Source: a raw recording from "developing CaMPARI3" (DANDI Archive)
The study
CaMPARI is a fluorescent calcium sensor that violet light converts permanently from green to red while calcium is high. Its fluorescence also dims reversibly on binding calcium, so it can follow activity live, with the opposite sign to GCaMP. To develop CaMPARI3, the authors expressed CaMPARI1 and candidate variants in mice with viral vectors and compared them by two-photon imaging of visual cortex.

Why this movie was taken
It is one of many recordings in that comparison. Living mouse phpV7-6 expresses CaMPARI1 variant 7 after retro-orbital injection of a PHP.N-capsid virus. Visual cortex, 100 µm deep by the recording's name, 950 nm excitation, during visual stimulation (type and timing not stored). Left: fluorescence; a calcium rise darkens. Right: same area, fall below each pixel's 85th percentile in noise units, from 1 (black) to 10 (white); a calcium rise lights up. 150 frames, 0.4 s apart, 0 to 59.6 s; each averages 12 raw frames, with smoothing in time and space. The crop (172 of 512 px wide) and excerpt were chosen using the authors' traces, not at random. No motion or bleaching correction. Flickering mottle is noise; movement, bleaching, stray light and vessel shadows can also show. Scale not recorded.

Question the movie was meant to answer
Does this variant's fluorescence change during visual stimulation, and if so where, when and how strongly?

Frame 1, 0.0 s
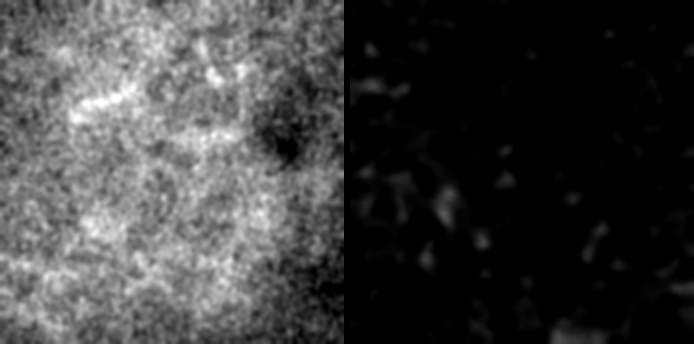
The tissue is superficial visual cortex, 100 µm down, near where layer 1 usually meets layer 2 in mice. Here dendrites and axons form a dense felt (neuropil) around sparse cell bodies. Neurons carrying the virus make CaMPARI1 variant 7, a circularly permuted fluorescent protein fused to calmodulin and its target peptide. When a neuron fires, voltage-gated channels admit calcium, and synaptic input adds more through NMDA receptors. Calmodulin binds that calcium and grips the peptide, which dims the chromophore until pumps and exchangers clear the ion. The experiment asks whether visually driven spiking produces dips large enough to see live; the permanent conversion would need violet light, which the background does not mention for this recording.

At this moment most of the tissue looks quiet. Diffuse sensor fluorescence fills the neuropil, and a few brighter, elongated segments are probably stretches of dendrite lying in the plane. No cell body with a sensor-poor nucleus can be recognised. The dark patch at one side is probably a vessel or its shadow rather than active tissue, since the fall map is empty there. That map shows only weak, scattered patches, the clearest a small elongated one on the edge of the bright irregular structure away from the vessel. It could be a calcium elevation in processes or a small soma, but a single frame cannot separate it from noise.

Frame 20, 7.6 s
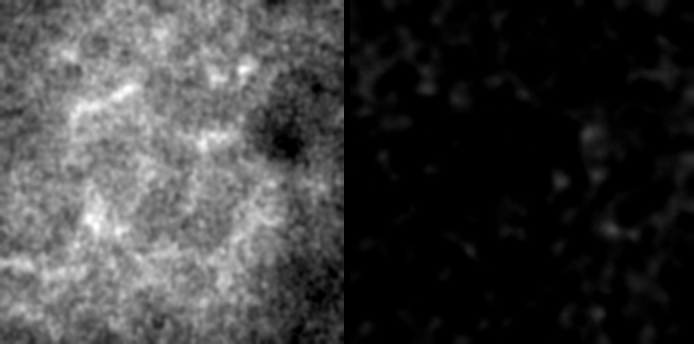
The processes at the bright irregular structure, on the side away from the vessel, begin the movie already dimmed and then recover. Their fluorescence lies 5 to 9% below its 4.8 s level from the start to 3.6 s, least at 1.2 s and deepest at 2.4 to 2.8 s, and it is restored by about 4.4 s. The fall map shows a compact spot on the structure with weak dimming in the neuropil around it; by 5.2 s the map is almost empty. A dip held in one place for over 3 s is more than flicker. A calcium load in a few processes or a small soma, then cleared by pumps and exchangers, would fit, but its onset precedes the movie and nothing ties it to a stimulus.

The long dendrite-like segment stays bright throughout, so its sensor reports no large calcium load. Its bent end and a few thin processes come and go in sharpness, which could be slight focal movement of the living brain or noise; the tissue does not slide sideways appreciably. The new weak patches at 7.6 s lie partly along the vessel border, where a small shift or a change in vessel calibre could mimic a calcium-driven dip.

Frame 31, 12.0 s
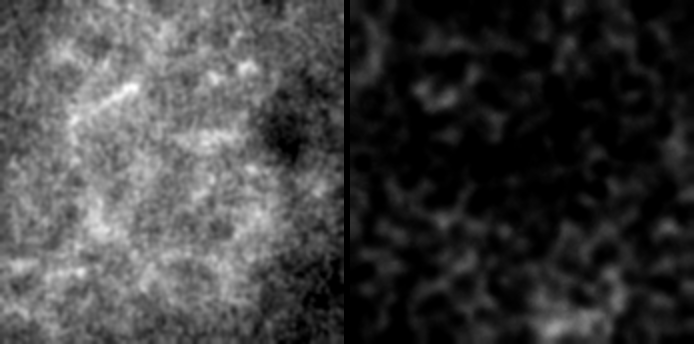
A patch of tissue beside the darker corner below the vessel now holds a sustained dip. It appears by 8.4 s and is still present at 12.0 s, strongest from 11.2 s on, when fluorescence there is about 7% below its brightest level. At 10.8 and 11.2 s it looks like a ring around a quieter centre. A calcium rise lasting a few seconds in local neuropil, or in a cell body whose nucleus contains little sensor, would fit. The ring lasts under a second, though, no bright cell outline underlies it, and the patch changes shape and stays far below the top of the scale. It also lies on the margin of a shadowed area, so a slow change in vessel calibre or focus remains possible.

By 12.0 s, weak dimming is spread through the neighbouring neuropil and reaches the bright irregular structure, while the field as a whole has lost between 3 and 4% of its fluorescence since 5.2 s. Shared synaptic input could do this, but so could a change in the light collected. The patch beside the long dendrite-like segment appears as the segment's bent end fades. The segment does not slip sideways appreciably, so a small change in depth or noise is likelier than displacement. Without stimulus times, none of this can be called a visual response.

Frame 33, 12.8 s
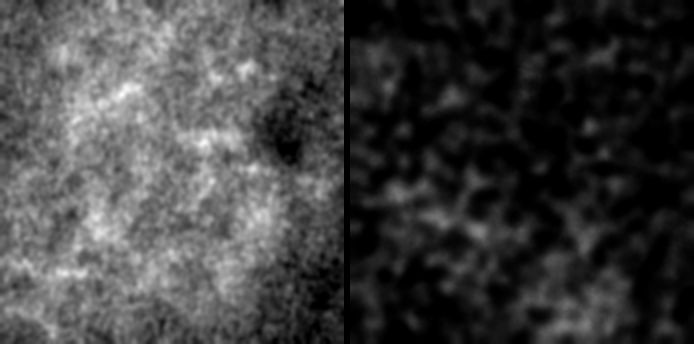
The tissue as a whole is at its dimmest so far: average fluorescence is lowest at 12.4 s, about 4% below its 5.2 s level. Within that, the bright irregular structure falls further, about 9%, and its dip persists at 12.8 s as a short chain of patches across and beside the structure. Synaptic input shared by neighbouring dendrites and axons could produce such a patchy rise over a weaker general one, and persistence over three frames makes flicker alone less likely. Because the whole field dims together, however, part of the fall may be a change in the light reaching or leaving the tissue, for instance through blood volume. The structure itself remains visibly bright.

Beside the shadowed corner, the earlier dip has become broader and less concentrated rather than clearing. No ring returns, which weakens the reading of a single cell body and favours neuropil or a slow change in the tissue.

The long dendrite-like segment pales with little matching signal in the fall map. Its loss roughly matches the general dimming, so it gives no clear evidence of either a calcium load or a focal shift.

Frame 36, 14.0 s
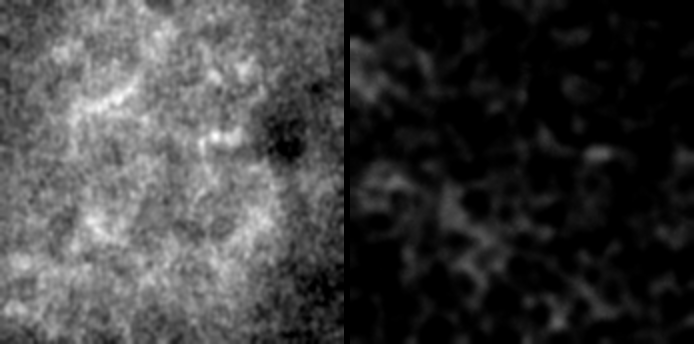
The broad dip beside the shadowed corner is now clearing. It is still strong at 13.2 s, then breaks up by 13.6 s and leaves only small remnants at 14.0 s, about 5.5 s after it first appeared. Pumps and exchangers removing calcium from neuropil would restore the sensor's fluorescence this way. The field as a whole brightens over the same second, so part of this recovery is not local. The short process beside the vessel regains its hooked outline, while another thin process farther from the vessel fades. A small change in focus could therefore contribute, although the field overall is no sharper or blurrier than before.

Near the bright irregular structure, weak dimming lasts throughout, changing from a streak to a branched band and fading slightly. Its persistence is compatible with a low, shared calcium rise in the neuropil, but no single cell or dendrite can be traced within it.

A small new dip holds at 13.6 and 14.0 s between the short process and the vessel. It could be a local calcium rise, but its position and the changing outline of that process make a focal change at least as likely.

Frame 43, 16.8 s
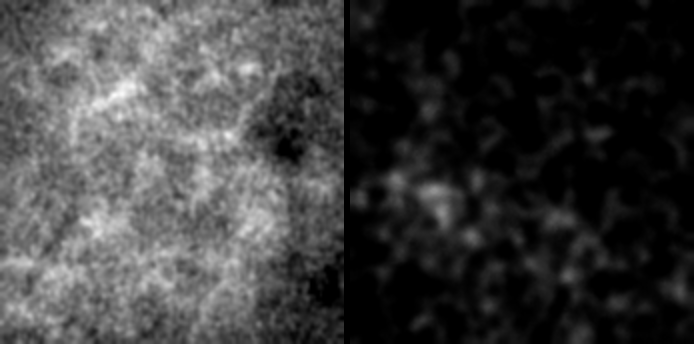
The neuropil on and beside the bright irregular structure now holds the movie's most persistent dip, and its focus tightens. The branched band breaks up by 14.4 s, leaving a compact spot over the structure at 14.8 and 15.2 s. At 16.0 s the dip is still there, and by 16.8 s it is stronger, centred on the structure's edge facing the long dendrite-like segment. Nearly 5 s of dimming in one neighbourhood suits repeated synaptic input or spiking that keeps calcium ahead of clearance, probably in a few processes or a small soma. Its shifting outline still does not trace a cell.

Movement remains a rival: the structure blurs as the spot forms, and the short process by the vessel loses its hook and flattens, while a thin process appears along the vessel border by 16.8 s. The dip near that process was gone by 14.4 s, which favours displacement or noise there. Weak new patches toward the shadowed corner are too brief to call activity.

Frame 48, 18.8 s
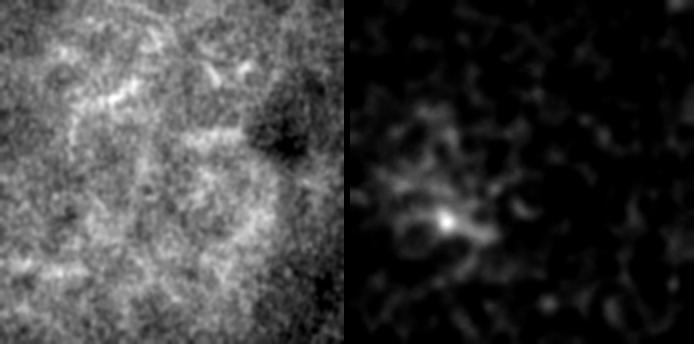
A few connected processes at the bright irregular structure are probably loading with calcium, in the movie's strongest candidate response so far. The earlier patch breaks up by 17.6 s; by 18.0 s a narrow, forked dip has formed, and it keeps its outline as its node climbs near the top of the scale at 18.8 s. A stable branched shape that deepens over about a second suits a dendrite, perhaps where it joins a small soma, with calcium entry outpacing clearance. This is the first dip here that resembles neuronal anatomy, and the structure beneath it, bright until now, has visibly faded.

Weaker dimming spreads from the node toward the long dendrite-like segment, compatible with shared neuropil input, while the patches toward the shadowed corner fade.

Focal movement still competes: the long segment's bent end sharpens, the short process by the vessel thickens and a thin process appears above it. The bright structure may partly have left the plane, so its return without refocusing elsewhere would favour calcium.

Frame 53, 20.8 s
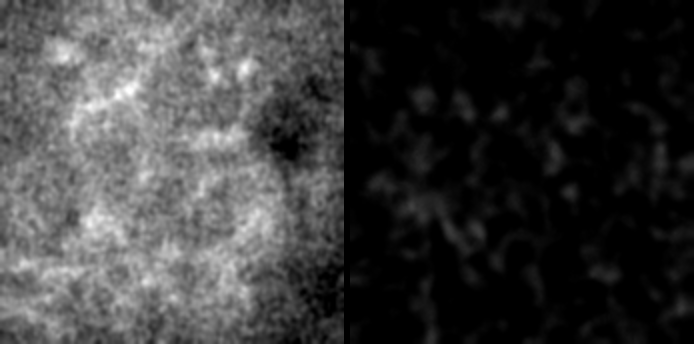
The processes at the bright irregular structure reach their deepest dip and then recover, completing the movie's clearest transient. Their fluorescence falls to about 16% below baseline at 19.2 s, and the node saturates the fall map at 19.2 and 19.6 s while both arms keep their outline. Recovery begins by 20.0 s; half the loss is regained by about 20.5 s and roughly two thirds by 20.8 s, when only a thin oblique streak remains. Such a course suits calcium entry that stops, followed by clearance. It is faster than calcium leaves purified CaMPARI1, about 0.29 per second or a half-time near 2.4 s (PMC6202339), so the variant or the warm brain may speed release. A graded halo of weaker dimming in the surrounding neuropil fades too, as shared input ending, or an active cell just out of the plane, would produce.

The short hooked process by the vessel breaks into separate spots, and a spot beyond the long segment sharpens, so focal movement is not excluded. Yet away from this site the tissue looks as sharp at the peak as at other times, and it does not slide sideways, so a local calcium transient is probable. The anatomy is less secure: the arm away from the vessel lies over no brighter process and turns darker than the neuropil. No stimulus link can be drawn.

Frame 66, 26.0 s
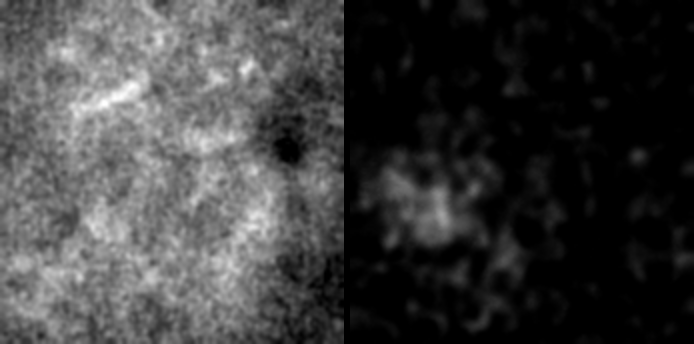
The neuropil around the bright irregular structure probably takes up calcium again, after several quiet seconds. Residual dimming is gone by 21.6 s, and the fall map stays almost empty through 24.4 s while the structure is bright and well defined, so local sensor is close to its calcium-poor state. By 25.2 s a diffuse dip covers the structure and the neuropil toward the long dendrite-like segment. By 26.0 s it has strengthened over the structure and spread to the side away from the vessel, and the structure has faded.

A return to the same neighbourhood favours recurring local activity over random flicker. This dip is broad and lacks the earlier fork, so shared synaptic input to many fine processes, perhaps with a cell body, fits better than one dendrite.

The long segment stays bright, which argues against general dimming, but its bent end fades from 24.4 s, just before the dip. A focal shift therefore remains possible, and the stimulus link is still unknown.

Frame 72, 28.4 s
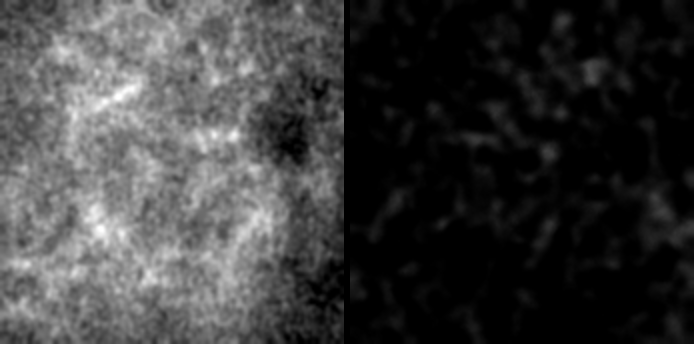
This calcium rise peaks and clears, and it now has a focal core: a single process or small soma probably loads hardest within more weakly active neuropil. By 26.4 to 26.8 s the dip deepens into a short bar reaching from the bright irregular structure toward the long dendrite-like segment. At 27.2 s it is a compact spot on the structure itself, about 15% below baseline and just touching the top of the scale, while weaker dimming grades away around it. This revises my reading at 26.0 s of broad neuropil input alone.

The surround fades first, from 27.6 s. The spot then weakens at 28.0 s and is nearly gone at 28.4 s, with the structure back at its resting brightness by 28.8 s. Loading takes about 2 s and recovery just over 1 s, consistent with calcium clearance once entry stops.

Focal movement is not excluded: the long segment's bent end returns and the short process by the vessel sharpens into a beaded row during recovery. At the peak itself, however, the tissue elsewhere is as sharp as usual. Recurrence at one structure supports local activity, but not a visual cause.

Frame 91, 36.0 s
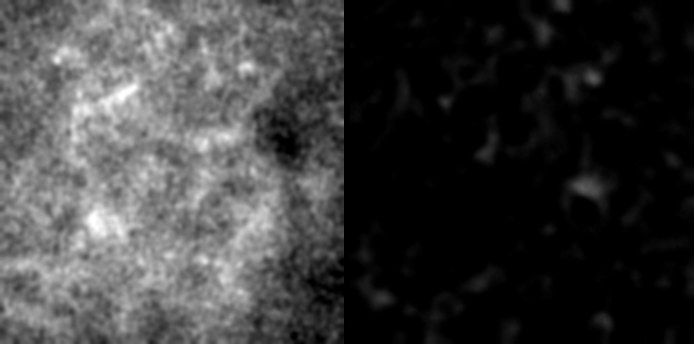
The neurons at the bright irregular structure rest after their second strong transient. That structure stays free of any strong dip and is compact and bright at 36.0 s, so its sensor reports little calcium load. With repeated events separated by several quiet seconds, intermittent firing or input fits better than sustained drive, though without stimulus times the gaps cannot be tied to visual epochs.

A small process near the vessel, the nearer of two spots above the short process, now begins to dim and recover in place: about 7% at 28.8 s and 10% at 32.0 s, staying low to 33.6 s and mostly back by 34.8 s. Its partner also dims at 32.0 s, inside a weak, widespread dimming of the neuropil toward the vessel that fragments by 33.6 s. Calcium in a bouton or a cross-cut dendrite, within shared low-level input, could do this; so could a slight change of focus, which both spots share.

A weak arched dip forms at 35.6 s between the short process and the curved process below it, and at 36.0 s it caps a quiet round centre. This could be the rim of a soma around a sensor-poor nucleus, but it stays low on the scale and no bright cell outline lies beneath it.

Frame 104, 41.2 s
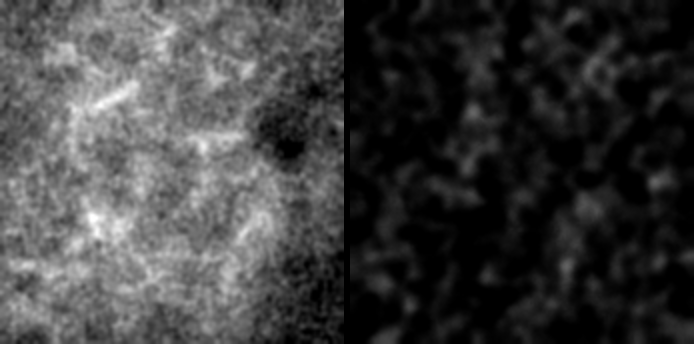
The neuropil shows weak, widespread dimming by 41.2 s, after nearly empty fall maps at 36.8 and 37.6 s and only scattered flecks through 40.4 s. The new dip spans most of the field with no cell outline, as average fluorescence falls by nearly 2% within about a second. A small calcium rise shared by many axons and dendrites could do this, as could slight axial movement or a brief drop in collected light. Bleaching alone would build more gradually.

The small process near the vessel dims again by about 8% at 38.4 s, partly recovers by 40.4 s and is falling again by 41.2 s. It does so without sliding sideways, so either a local calcium load or a slight change in depth could explain it. The arched dip at 36.0 s is gone by 36.8 s, which weakens my suggestion of a soma rim.

A small dip beside the vessel-side end of the long dendrite-like segment holds from 40.0 to 41.2 s. However, thin processes between that segment and the short one by the vessel showed at 38.4 s and have faded by 39.6 s, so a focal change is at least as likely as calcium. The bright irregular structure stays bright without a strong dip, so no new transient is evident there.

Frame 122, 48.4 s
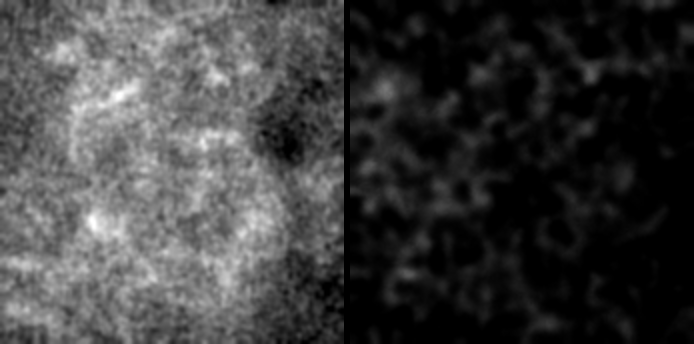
The small process near the vessel, the nearer of the two spots above the short process, dims and recovers twice more, and more deeply than before. The spot fades by 14% at 42.4 s under a compact dip, the strongest of this interval though below the scale's top; the dip is weaker at 43.6 s and nearly gone by 44.4 s, when the spot is visible again. It fades by 12% at 46.0 s and half recovers by 48.0 s. Calcium entering a bouton or a dendrite seen in cross-section could do this, and its partner stays bright at 46.0 s. By 47.2 s, though, the spot is sharp with only a crescent of dimming along one edge. The surrounding tissue does not slip sideways appreciably, so an oblique process sliding slightly through the focal plane is the likelier form of movement. Calcium and such movement cannot be separated here.

The neuropil's broad dimming at 41.2 s has mostly gone by 43.6 s, which excludes bleaching as its cause. A faint version at 48.4 s, away from the vessel, is within the flicker. The bright irregular structure stays bright without a strong dip in the frames shown, so its transients remain the best evidence of activity.

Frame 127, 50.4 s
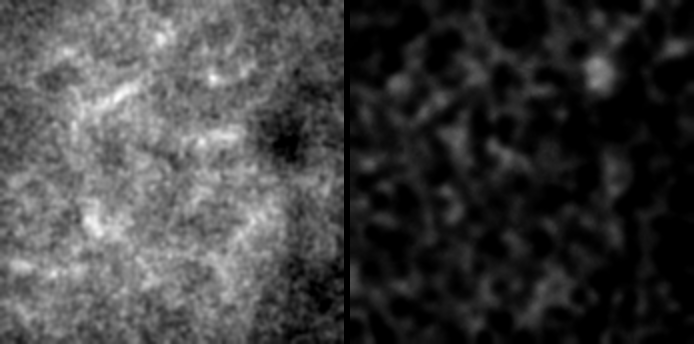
The small process near the vessel may be loading with calcium once more, in a run of dips that return every few seconds. After a shallow dip of about 10% at 48.8 s its spot is distinct at 49.2 and 49.6 s, then thins into a faint curve as a compact dip strengthens over it, 12% below its brightest level at 50.4 s. Its partner stays bright, so any calcium entry would be confined to one process, perhaps a bouton or a dendrite in cross-section.

A change of depth is at least as likely. A thin process at the vessel border shows at 49.2 s and fades by 50.4 s, the spot beyond the long dendrite-like segment sharpens, and that segment's bent end fades, as a slow change of focal plane would produce. In other mouse cortex, axial shifts of a few micrometres change the brightness of structures this small (PMC7318612).

The neuropil's faint dip around that bent end clears by 49.2 s, and weak patches then appear across the field as its average fluorescence falls by about 1%. The bright irregular structure narrows without a strong dip, so no new transient appears there.

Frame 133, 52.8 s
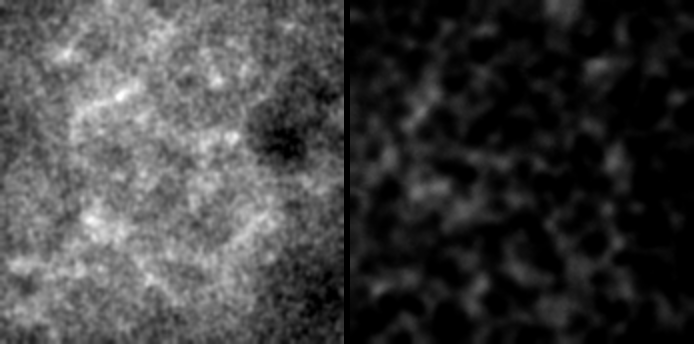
The field as a whole reaches one of its dimmest states, about 4% below its level at 5.2 s, between 50.8 and 51.6 s, and weak patches cover much of the fall map. A calcium rise shared by the neuropil could do this, but so could a change in collected light, and slow loss of fluorescence over the movie adds to it. The dimming eases by 52.4 s.

The small process near the vessel barely recovers from its latest dip. The dip weakens from 51.6 s, but the spot is still about 10% below its brightest level at 52.8 s. Calcium held in a bouton or a cross-cut dendrite could do this; a process drifting slowly out of the plane could as well.

A dip lies along the side of the long dendrite-like segment away from the vessel, strongest near its elbow, where fluorescence stays about 11% low from 50.8 to 52.8 s. The rest of the segment stays bright, so either local calcium or a slight shift is possible, and its bent end reappears by 52.4 s. By 52.8 s the short process has shrunk toward its vessel end, while the curved process below it sharpens into a thin line, which favours some change of focus.

The neuropil between the long segment and the bright irregular structure shows a weak dip at 52.4 and 52.8 s. The structure broadens and pales slightly, but no strong dip covers it.

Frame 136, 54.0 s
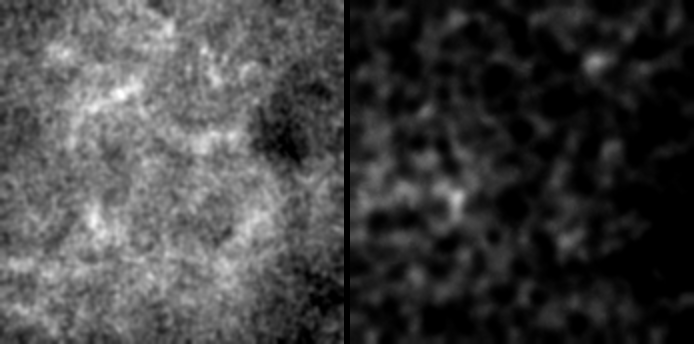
The neuropil bordering the bright irregular structure may be starting another calcium rise, on the side where the second strong one built up. The weak dip between that structure and the long dendrite-like segment gathers into a curved band by 53.2 s. Its arm nearest the structure then becomes a short bar at 53.6 s and strengthens at 54.0 s, while weaker dimming spreads through the neuropil farther from the vessel, itself about 8% down by 54.0 s. Progressive loading of one process within weakly active neuropil would look like this, but the bar stays below the top of the scale.

The structure narrows and loses its vessel-side part, yet its core stays bright. Focus may be changing too: the spot beyond the long segment blurs, another process sharpens farther along, and the short process extends again. A slow axial shift could therefore contribute to the bar.

The small process near the vessel has not recovered; it stays about 10% dim, and the dip over it sharpens again at 54.0 s. A faint curved outline is visible beside it, so a process partly out of the plane remains as likely as a calcium rise.

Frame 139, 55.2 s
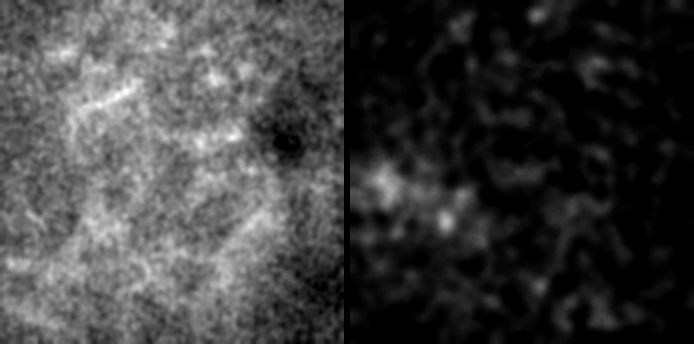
Another calcium rise at the bright irregular structure is now more likely, because the dip has moved from its border onto its core. The bar grows into a hook by 54.4 s, its far end becomes strongest at 54.8 s, and by 55.2 s a compact spot remains over the core, which has paled by about 12%. The second strong transient also went from bar to spot, so the same process or small soma may be loading again, though this dip is still weaker.

A second patch, already growing in neuropil farther from the vessel, matches it: that tissue is 11% down at 54.8 s, when the patch is the strongest in the field, and it persists as dimming elsewhere declines. Shared input to nearby processes could link the two sites, but no process can be traced between them.

Focus is probably changing: the long dendrite-like segment and the spot beyond it sharpen, and thin processes appear on both sides of the structure. Its core may therefore be partly leaving the plane. The small process near the vessel loses its compact dip in the map but stays about 9% dim, so that refocusing does not restore it.

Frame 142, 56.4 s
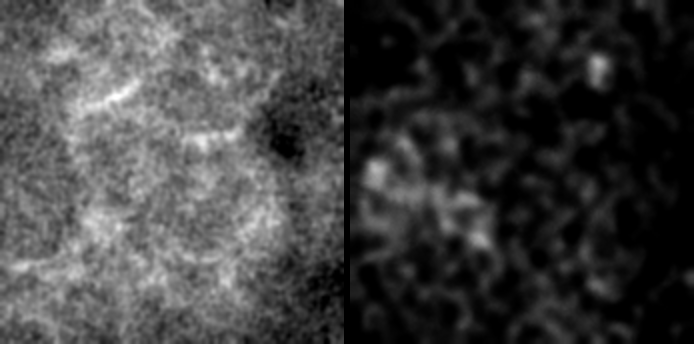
This calcium rise at the bright irregular structure does not reach the depth of the two strong ones, but it also has not ended: the sensor at the core regains only about a quarter of its loss and is still 9% dim at 56.4 s. The compact spot weakens and splits in two by 55.6 s. At 56.0 and 56.4 s, patches outline a ring offset toward the vessel, strongest on its vessel-side edge by the end, while the core looks more compact again. Calcium in soma cytoplasm around a sensor-poor nucleus could make such a ring, but its edges shift in strength, no cell outline underlies it, and a core changing depth could leave a similar margin. The loss may be a few processes loading unequally.

The neuropil farther from the vessel stays about 10% dim, but its patch breaks up and spreads, joining the ring through a faint band. The field as a whole dims with it. Shared input is possible, yet focus is changing: the curved process sharpens into a thin arc and a nearby process fades.

The small process near the vessel fades further, to 13% below its brightest level at 56.4 s. A further slip out of the plane or another calcium load would both fit.

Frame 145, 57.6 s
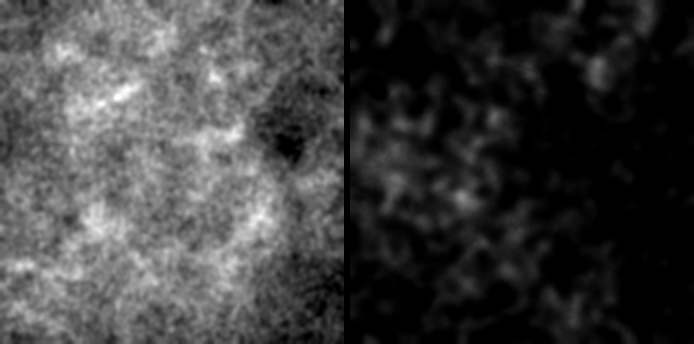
The tissue around the bright irregular structure is returning toward a calcium-poor state, though the structure is still about 7% dim at 57.6 s. The way the ring comes apart does not look like one cell clearing its cytoplasm. Its vessel-side edge stretches into an oblique streak at 56.8 s, thins at 57.2 s and is nearly gone at 57.6 s, while the edge facing the long dendrite-like segment shrinks to a weak spot. This weakens the soma-rim reading at 56.4 s. Over the same second, the neuropil farther from the vessel loses its concentrated patch and keeps only diffuse dimming, as pumps and exchangers clearing a small, shared calcium load would produce. The whole field brightens as well, by about 1%, so part of the recovery is general.

Focus may change too: the curved process loses its thin arc, and the short process fades at its far end while its vessel end stays bright. The small process near the vessel reaches its deepest dip of the movie at 56.8 s, 15% below its brightest level, and has only partly recovered by 57.6 s as its partner sharpens. Calcium and a change in depth remain equally open there.

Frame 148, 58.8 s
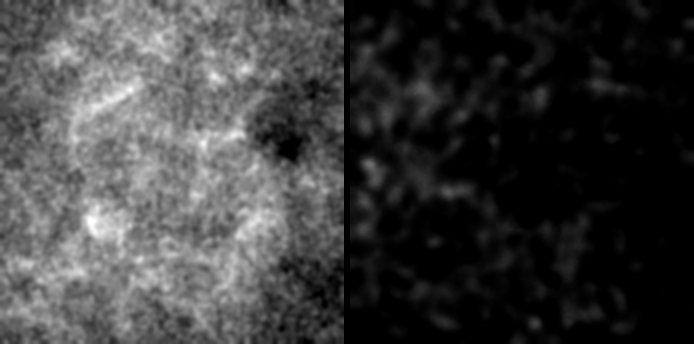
The processes at the bright irregular structure are back near a calcium-poor state, and this last, weaker rise has ended. By 58.4 s the structure is compact and among the brightest features, with an almost empty fall map over it, and by 58.8 s its fluorescence is within 2% of baseline. The last spot on its border flattens into a faint bar in the neuropil toward the long dendrite-like segment. Calcium clearance would restore the sensor, but the segment's bent end reappears at 58.4 s, so refocusing may account for part of the brightening.

The neuropil farther from the vessel recovers less: it shows only weak, shifting patches but is still about 6% dim, so a small shared load or slow loss of fluorescence may remain.

The small process near the vessel regains its spot by 58.4 to 58.8 s as its dip thins to a streak. Because the short process and the curved process also change outline, a focal change remains as likely as calcium there. The two strong transients at the irregular structure remain the best candidates for activity, still without a stimulus link.

